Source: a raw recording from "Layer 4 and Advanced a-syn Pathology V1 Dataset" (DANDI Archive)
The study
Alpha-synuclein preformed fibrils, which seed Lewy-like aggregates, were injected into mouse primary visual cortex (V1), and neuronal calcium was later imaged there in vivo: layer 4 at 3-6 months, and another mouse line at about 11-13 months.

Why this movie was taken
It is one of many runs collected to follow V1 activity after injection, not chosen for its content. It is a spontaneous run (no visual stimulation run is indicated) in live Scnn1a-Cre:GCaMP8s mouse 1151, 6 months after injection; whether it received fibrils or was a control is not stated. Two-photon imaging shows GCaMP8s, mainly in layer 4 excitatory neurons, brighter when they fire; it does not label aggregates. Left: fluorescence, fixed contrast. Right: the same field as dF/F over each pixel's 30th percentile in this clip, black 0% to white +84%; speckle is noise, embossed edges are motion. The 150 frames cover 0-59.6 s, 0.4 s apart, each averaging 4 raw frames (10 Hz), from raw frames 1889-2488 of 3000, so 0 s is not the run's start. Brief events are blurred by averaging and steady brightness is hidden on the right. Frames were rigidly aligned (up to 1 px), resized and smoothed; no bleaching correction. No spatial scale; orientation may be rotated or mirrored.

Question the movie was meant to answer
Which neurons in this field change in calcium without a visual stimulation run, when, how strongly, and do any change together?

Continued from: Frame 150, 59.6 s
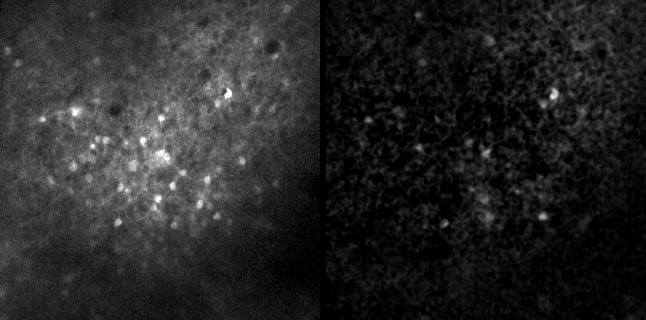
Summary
Layer 4 excitatory neurons receive thalamic input and excite or, through interneurons, inhibit one another. Spiking admits calcium, which brightens GCaMP8s until it is cleared. Here somatic activity was sparse and the active set kept changing. At 0 s about half a dozen somata were raised. One of the touching pair was strong at 0-1.6 s, weaker at 4.0 s, and strong again by 6.8 s. The cell below it rose from 6.4 s, fluctuated, sat at the ceiling at 13.6-16.8 s and was weak by 19.2 s. An upper-right cell flared at 16.8 s, fired two long bouts with ceiling signals near 24.0 s and 27.6-32.0 s, and fired again at 59.2 s. Other later bursts included left-side cells at 38.4 and 52.0-54.0 s, three overlapping cells near 46 s, and the triangular cell at 56.4-56.8 s. Brief field-wide rises of about 10-17%, as at 6.8, 13.6, 36.4, 38.4, 40.8 and 58.8 s, spared many quiet somata and mostly came without measurable displacement, so calcium in dendrites and axons is the likeliest source. The tissue did shift lastingly near 20.8 s and again near 52 s.

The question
The movie answers partly. It shows which somata change and roughly when: the touching pair and the cell below it at 13.6 s, the upper-right cell at 24.0-32.0 s, and the left-end cell at 52.0-54.0 s, with a smooth decay that fits calcium clearance. Strength is only partly answered, because several cells reached or neared the +84% ceiling. Some cells changed together, such as the right-hand partners at 4.0-10.0 s, three cluster cells at 45.6-46.4 s and several at 50.0-50.4 s, but most also diverged. The signal between somata rose together across the field, yet only a few somata joined each rise, so a population-wide somatic burst was not seen; small depth shifts cannot be fully excluded. The pair's drop after 20.4 s spans the tissue shift and cannot be read as lost activity. Spike counts and any effect of fibrils cannot be read.

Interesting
1. Some neurons stayed raised for many seconds, such as the cell below the pair (about 7-17 s) and the upper-right cell (27-33 s). This could mean sustained firing or slow calcium handling; confidence in a prolonged signal is high, in its cause low. Cell-attached recording during imaging would separate them, and comparing known fibril and control animals would test relevance to disease.

2. The left-of-centre neuron began bursts in the same frames as the field-wide rises at 36.4 and 37.6 s, while most neighbours stayed quiet. It may be more tightly coupled to network drive than they are. Confidence is low to moderate, given two events. Longer runs with neuropil subtraction, plus pupil and running records, would test whether some cells reliably follow the shared signal.

3. Across 20.4-22 s, 42 of 95 measured somata dimmed and 24 brightened, as the fine structure of the tissue changed abruptly and lastingly. A depth shift probably explains much of the apparent turnover, more than bleaching would, though a change in arousal could have caused both movement and new firing. Confidence in the shift is high, in any state change low. A static red marker, volumetric imaging and behavioural records would separate them.

